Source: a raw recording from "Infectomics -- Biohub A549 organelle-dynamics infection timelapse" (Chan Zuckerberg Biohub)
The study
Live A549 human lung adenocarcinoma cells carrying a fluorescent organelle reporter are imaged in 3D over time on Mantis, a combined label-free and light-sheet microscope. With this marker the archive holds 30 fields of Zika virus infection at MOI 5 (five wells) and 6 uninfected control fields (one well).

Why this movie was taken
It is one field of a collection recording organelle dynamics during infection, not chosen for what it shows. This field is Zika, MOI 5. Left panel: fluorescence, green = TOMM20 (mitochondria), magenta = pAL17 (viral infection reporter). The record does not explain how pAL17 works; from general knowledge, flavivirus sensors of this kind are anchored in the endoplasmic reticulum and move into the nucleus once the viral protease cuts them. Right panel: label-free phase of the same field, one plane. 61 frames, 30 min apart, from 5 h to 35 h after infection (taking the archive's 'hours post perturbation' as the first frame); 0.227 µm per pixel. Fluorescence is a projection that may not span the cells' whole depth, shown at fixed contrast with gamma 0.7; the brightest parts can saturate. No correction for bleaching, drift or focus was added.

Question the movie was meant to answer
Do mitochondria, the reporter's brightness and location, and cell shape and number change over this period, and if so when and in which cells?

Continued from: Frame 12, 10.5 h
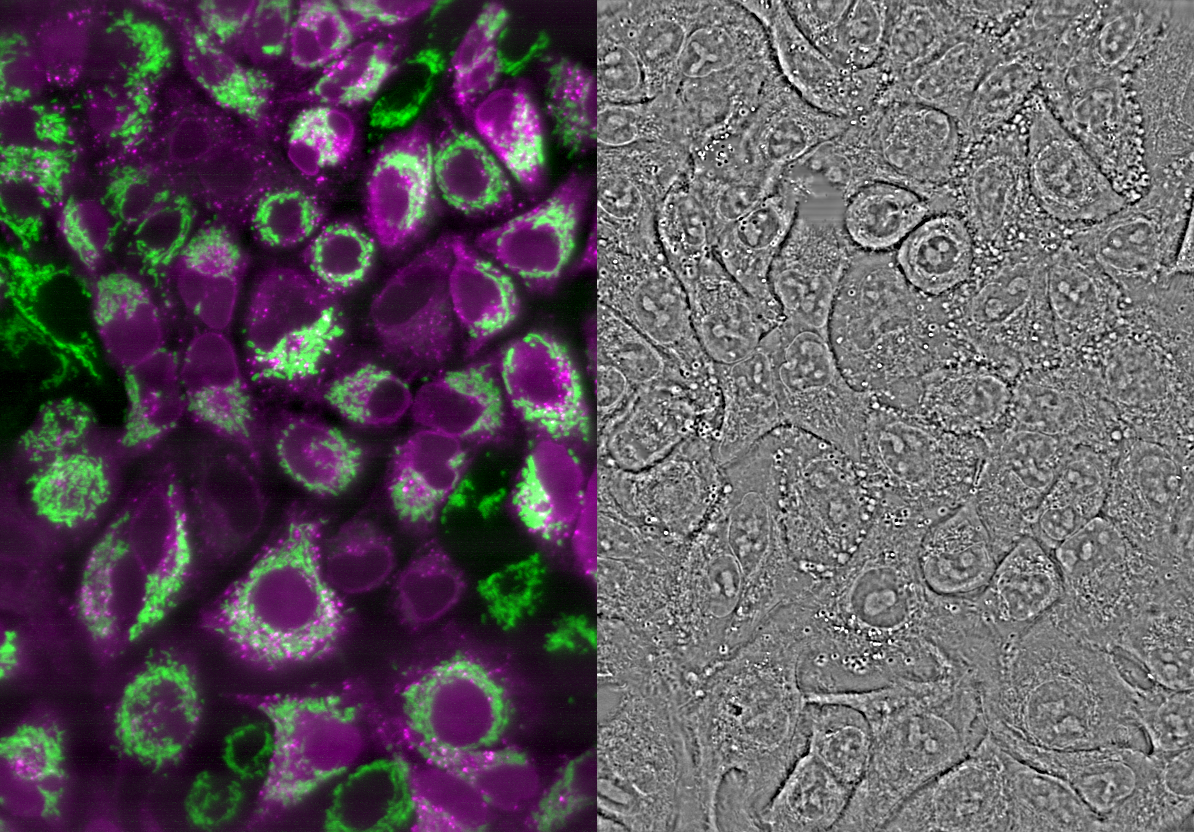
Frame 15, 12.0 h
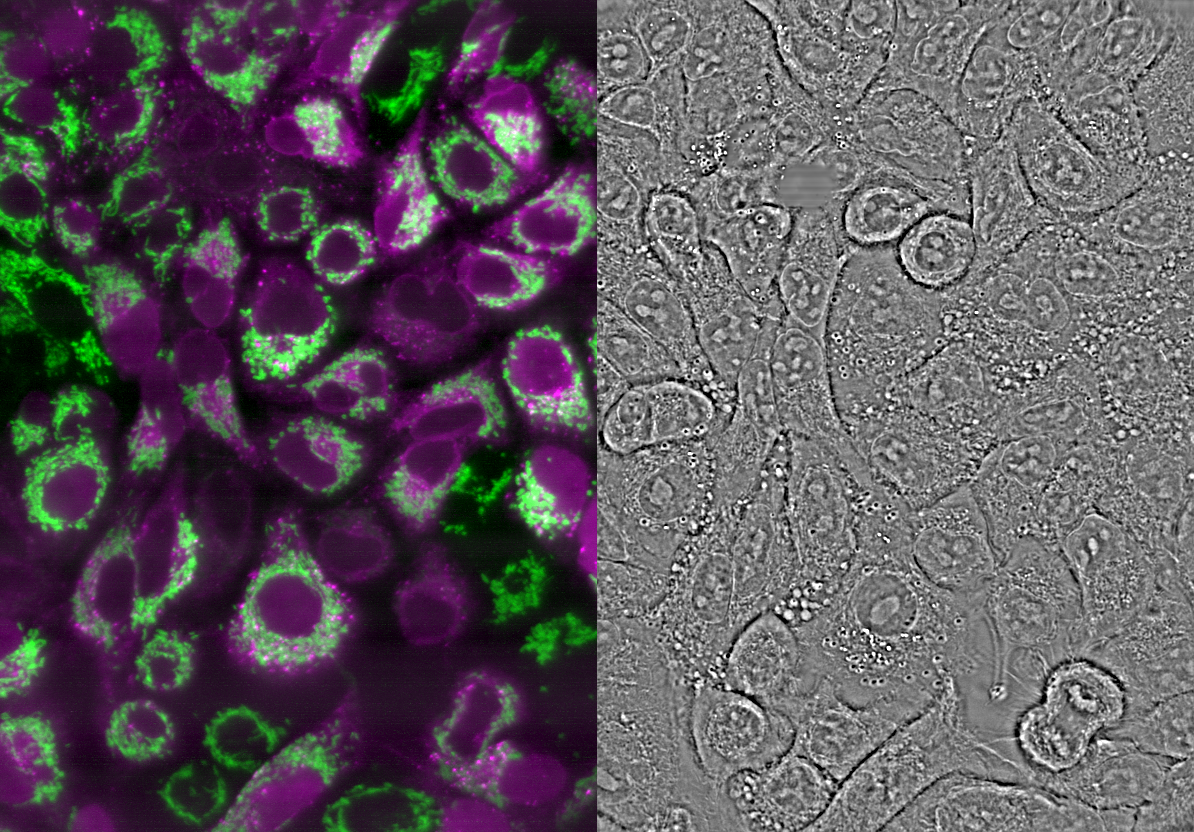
Division continues, with no sign of viral arrest. The sphere at the left edge has split by 11.0 h into two cells with compact TOMM20 rings, which stay pressed together inside one sharp outline. Near the lower left of the sheet, a flat cell's TOMM20 ring breaks into scattered short mitochondria as it rounds by 11.5 h; by 12.0 h two daughters carry separate rings. At the lower right, a pAL17-positive cell still flat at 11.5 h has pinched into a dumbbell by 12.0 h, with mitochondria along both lobes, so the actomyosin ring is probably cutting it in two.

The thick-mitochondria cell corrects my suspicion of early stress: its one-sided clump opens into a cup of shorter pieces reaching around the nucleus, so that asymmetry was reversible. The compact pair present since 5 h keeps nucleoli and TOMM20 rings, again making mitosis unlikely.

One non-dividing cell's nuclear area becomes kidney-shaped. Zika replication compartments can indent nuclei in other work, but crowding or a naturally lobed nucleus could too. pAL17 shows no sheet-wide nuclear gain; a pAL17-rich cell at the right edge drifts up slightly, from about 0.7 to 0.8 nuclear over cytoplasmic.

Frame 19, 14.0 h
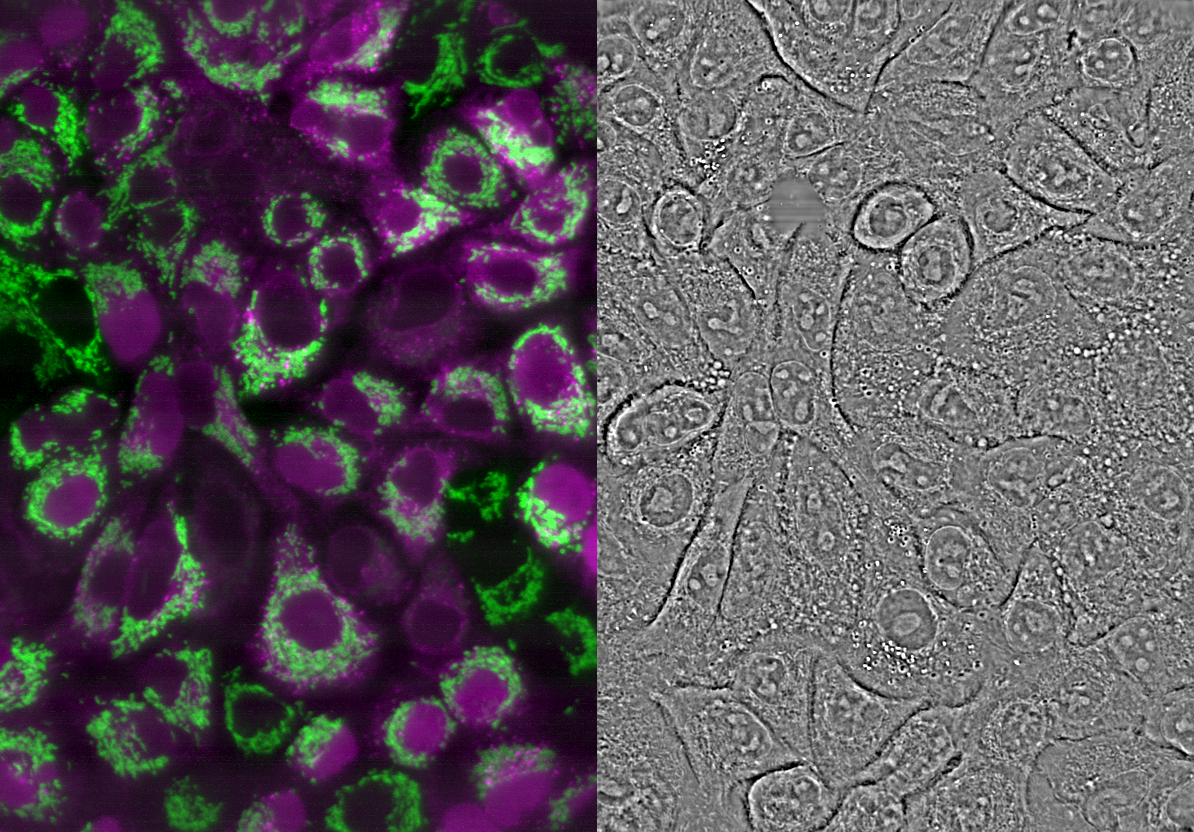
PAL17 now gains in some nuclei beyond anything seen earlier, while the sheet keeps dividing and closes its open space. In a ringed, non-dividing cell at the left, nuclear signal goes from level with the cytoplasm at 12.0 h to about 1.6 times it at 14.0 h, and the nucleus itself brightens while the field dims. A right-edge cell rises from 0.8 to 1.3. Bleaching cannot raise nuclear signal, and the TOMM20 ring stays in place, so release of reporter by viral protease is likely. A dengue sensor of this design moves into the nucleus from about 8 h, half-maximal near 14 h [PMC9640912].

The dumbbell cell finished cytokinesis by 12.5 h; its daughters flattened and regained TOMM20 rings within that half hour. Their nuclear ratio climbs from 1.0 to 1.5–1.7 by 14.0 h, above the mother's 0.8–1.1, so re-import of a soluble pool is not enough to explain it. A spindle-shaped cell at the lower edge rounded by 12.5 h and formed two spheres by 13.0 h; nuclear pAL17 with mitochondria capped to one side follows from 13.5 h. The lower-left daughters have respread into broader networks.

Other cells do not respond: two adjoining ones show pAL17 outlining dark nuclei, which fits reporter still held in the nuclear envelope and reticulum. The indented nucleus has become more oval, making a lasting viral indentation less likely.

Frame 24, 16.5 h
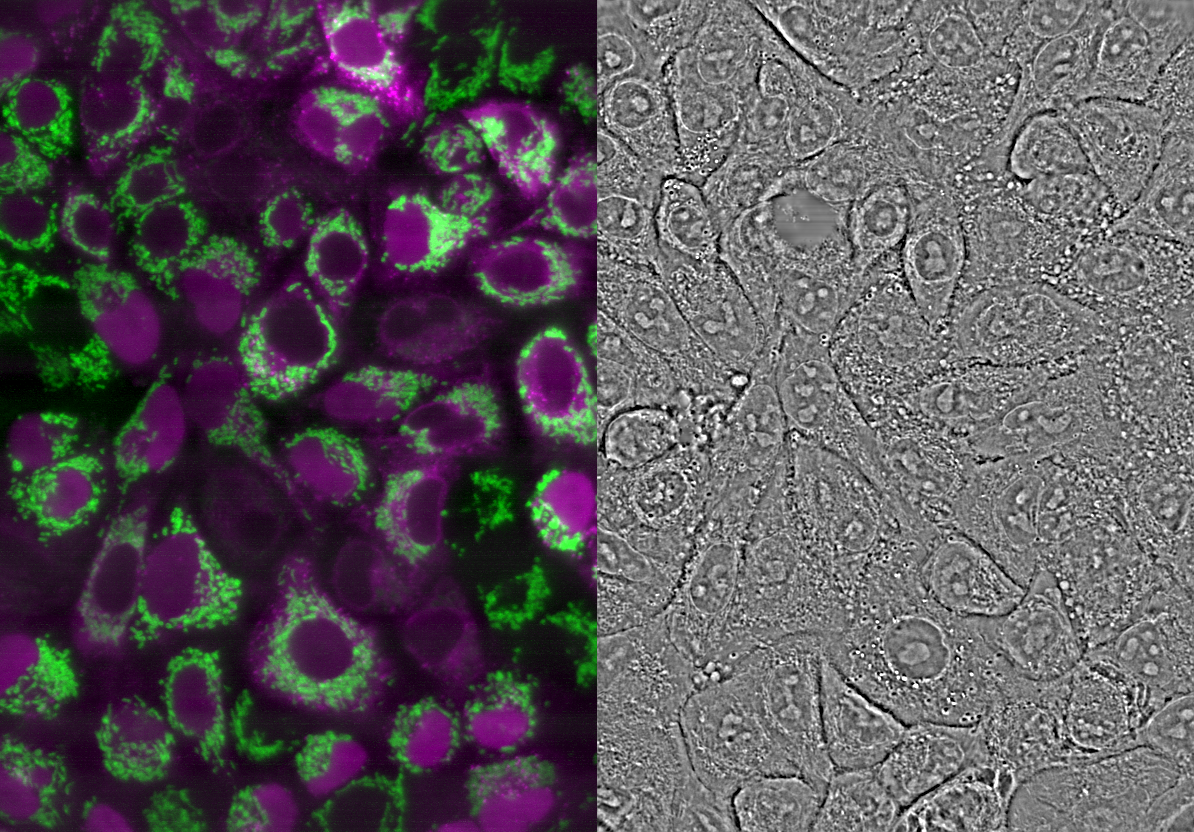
The sheet now shows its first convincing cell death, while other cells still divide. Beside the left edge, the two sharp-rimmed sisters born around 11 h stand apart by 15.0 h, and by 15.5 h one has broken into a cluster of blebs that persists. That suggests apoptosis: caspase-driven contraction tearing the cortex from the membrane. Viral stress, a failed division or light damage could trigger it, and one death cannot tell them apart. Its sister stays intact, with TOMM20 around a pAL17-positive nucleus.

At the upper right, a ringed cell rounds by 15.5 h, elongates by 16.0 h and becomes two compact cells by 16.5 h, each carrying short mitochondria, so infection has not stopped mitosis. The compact pair present since 5 h has softened, and one tapers, as poorly spread cells would on attaching better.

Nuclear pAL17 keeps building in more cells. The ringed cell at the left reaches more than twice its cytoplasm, a cell above it about 2.4 times, and the dumbbell cell's daughters 2.2–2.7 times. Next to the new division, another cell changes more slowly from cytoplasmic pAL17 (0.7) to a smooth nuclear fill (1.1); I will follow it as a further candidate for protease release. A large ringed cell in the lower centre stays near 0.7, so the response differs sharply between neighbours.

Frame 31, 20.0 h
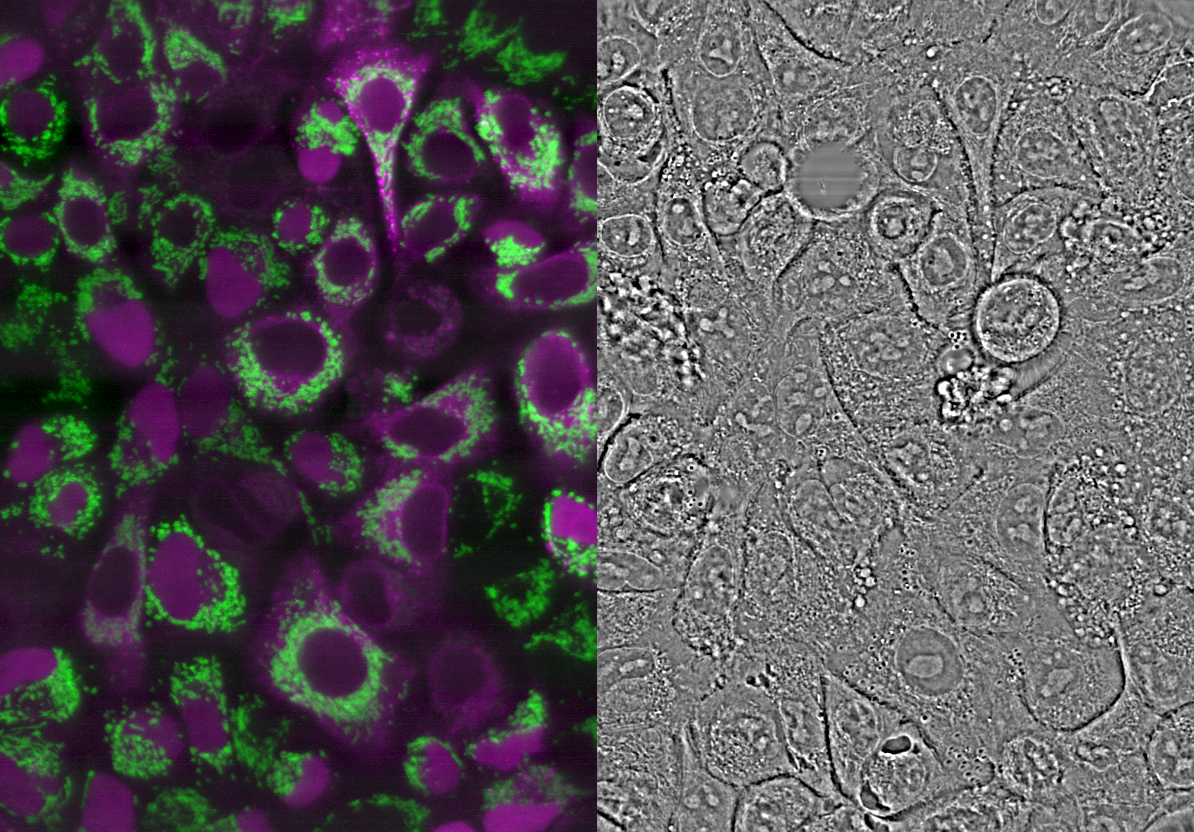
Cell death is spreading while division continues, and it does not need nuclear pAL17. At the left edge, a large cell with bright TOMM20 and a pAL17-dark nucleus looks intact at 19.5 h and is a field of blebs at 20.0 h, its TOMM20 suddenly dimmer.

A cell in the middle of the upper right, whose nuclear pAL17 had risen gradually from 0.7 of its cytoplasm at 14 h to 1.3 by 18.5 h, rounds, draws its mitochondria to one side by 19.0 h and is a cluster of blebs by 19.5 h, with its nuclear pAL17 lost and only a small TOMM20 remnant. Such fast collapse fits apoptosis.

The slower candidate for protease release nearby also deteriorates after reaching about 1.5: its TOMM20 network condenses into a very bright clump by 19.0 h and phase shows bubbling there, though pAL17 persists. Death after nuclear filling fits viral damage, but many surviving cells also have filled nuclei. Below the top edge, another cell shrinks as cytoplasmic pAL17 fades around a smaller filled nucleus, either protease release or compaction.

The pair from the 16.5 h division respreads with TOMM20 rings. A TOMM20-poor cell rounds at 18.0 h and probably divides, leaving adjoining nuclei; another rounds beside the debris at 20.0 h, perhaps entering mitosis.

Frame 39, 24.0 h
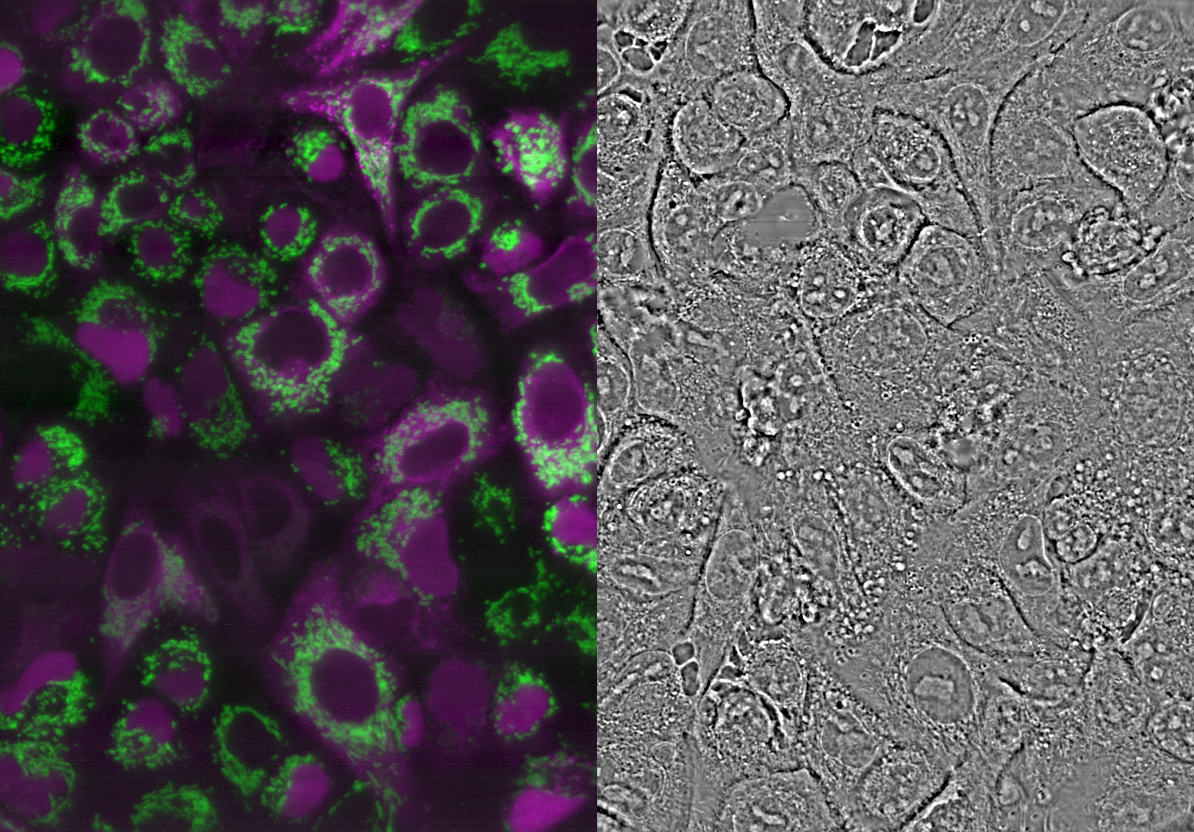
Cell loss is accelerating, and two of the cells lost here already held nuclear pAL17. A large TOMM20-ringed cell left of centre in the lower half, whose nuclear signal had climbed from half its cytoplasm at 14 h to almost twice it by 22.0 h, is intact at 22.5 h and gone by 23.5 h, with blebbed debris in its place and both markers lost. By 24.0 h a filled-nucleus cell above it has shrunk to a small pAL17 remnant, also beside blebs. Such fast collapse fits apoptosis; this supports a link between filled nuclei and death, but similar neighbours survive.

The slower candidate for protease release declines unevenly: its TOMM20 clump loosened by 21.5–22.5 h before shrinking again, so its decline is not a one-way collapse.

Mitosis persists. At the upper left, a large ringed cell disperses its mitochondria as it rounds at 23.0 h, pinches by 23.5 h and is two daughters with their own mitochondria by 24.0 h. The TOMM20-poor sphere beside the debris divided by 20.5 h, and its flattened daughters have faint, filled pAL17 nuclei. At the upper right, a pAL17-rich cell spreads mitochondria across its former nuclear clearing by 23.5–24.0 h, perhaps entering mitosis. Surviving cells mostly keep perinuclear TOMM20 networks.

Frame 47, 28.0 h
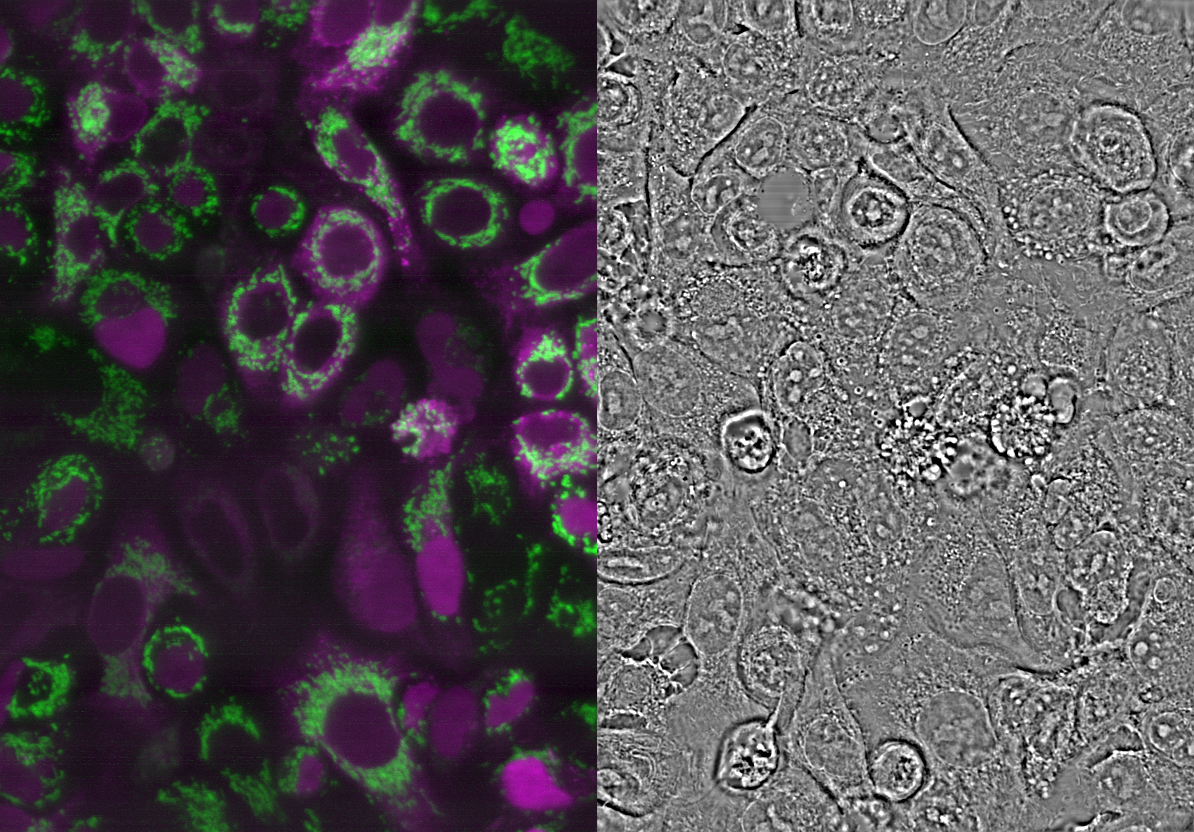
Death now reaches cells of differing pAL17 pattern, while mitosis still succeeds. The large TOMM20-ringed cell near the centre rounds by 26.0 h with its network dispersed into short pieces, splits by 27.0 h and has two daughters with rebuilt rings by 27.5 h. At the right edge, a bright pAL17-positive cell draws up at 27.5 h with its nuclear pAL17 reduced, and two nucleated cells with their own mitochondria lie there by 28.0 h, so it probably divided despite long-standing diffuse nuclear reporter.

Meanwhile, a filled-nucleus cell beside the central mother shrinks at 26.0 h and is nearly gone by 26.5 h amid blebs. At the lower left, another filled-nucleus cell is intact at 25.0 h and has lost both markers by 25.5 h, replaced by blebs. Nearer the top edge, a third loses nuclear pAL17 by 26.0 h, leaving a TOMM20 clump that then disappears. A fourth, right of centre, kept more pAL17 in cytoplasm than nucleus (ratio about 0.7) and still had its network at 27.0 h, but is a blebbed cluster by 27.5 h, probably apoptotic. Nuclear filling is therefore common before death but not required.

The slower protease candidate has lost its TOMM20, leaving a rounded pAL17 body. The upper-right cell I suspected of entering mitosis rounds but has not divided after four hours, so stress or mitotic delay now fits better.

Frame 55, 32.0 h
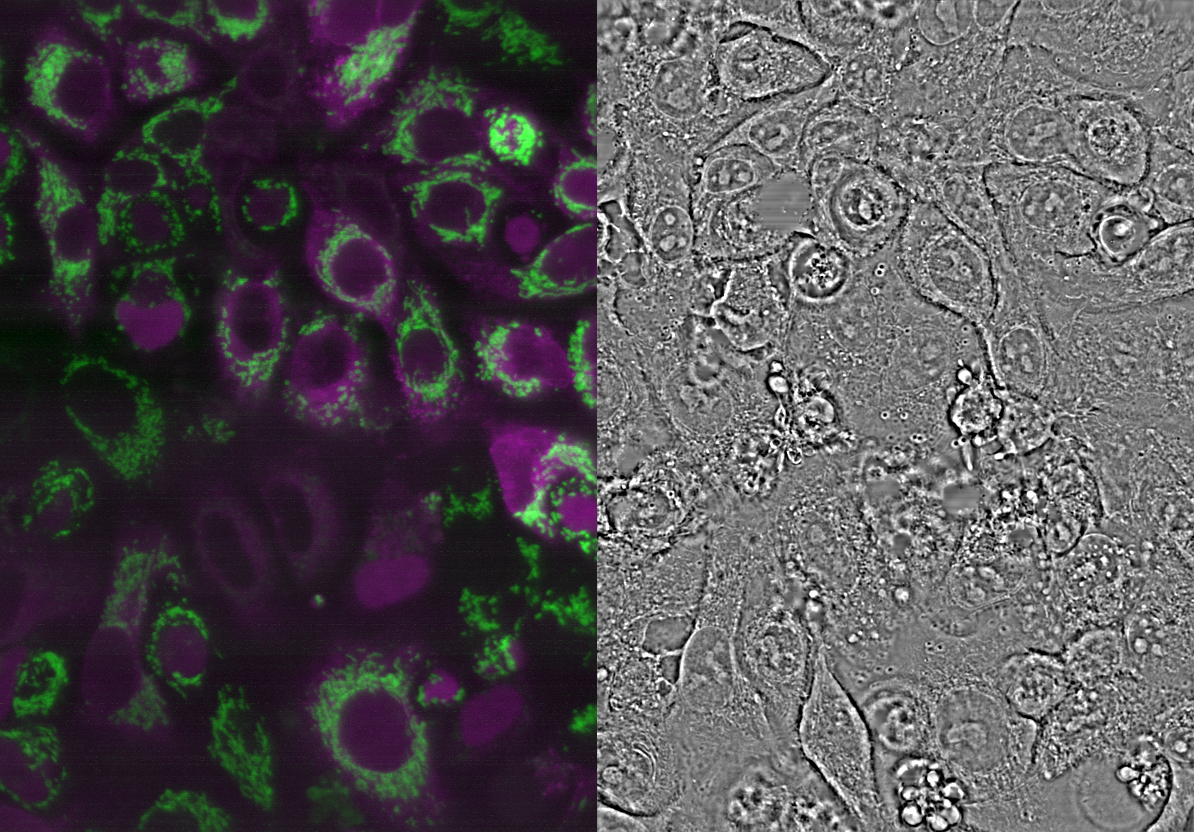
Death now outpaces division: several cells collapse, and I can identify no clear new mitosis. The very bright pAL17 cell at the lower right loses most of its signal as it blebs by 29.0 h. Between 30.5 and 31.5 h, a cluster of filled-nucleus cells around the centre loses TOMM20 networks and pAL17, with fresh blebs in their place, probably apoptosis. Neighbours could share infection or harmful signals, but dim pAL17-poor cells also fragment.

Survivors reoccupy the space. An elongated cell slides past its round neighbour into the gap, mitochondria massed toward its front, and rebuilds a perinuclear ring by 31.5 h.

The daughters born by 27.5 h separate and their TOMM20 dims slightly by 31.5 h, but their nuclei stay darker in pAL17 than their cytoplasm throughout (ratio about 0.2–0.5), with only small shifts that focus and flattening can explain. They therefore show no convincing protease release even at 32 h. The upper-right rounded cell has compacted its mitochondria into a tight ball without dividing, favouring stress over mitotic delay.

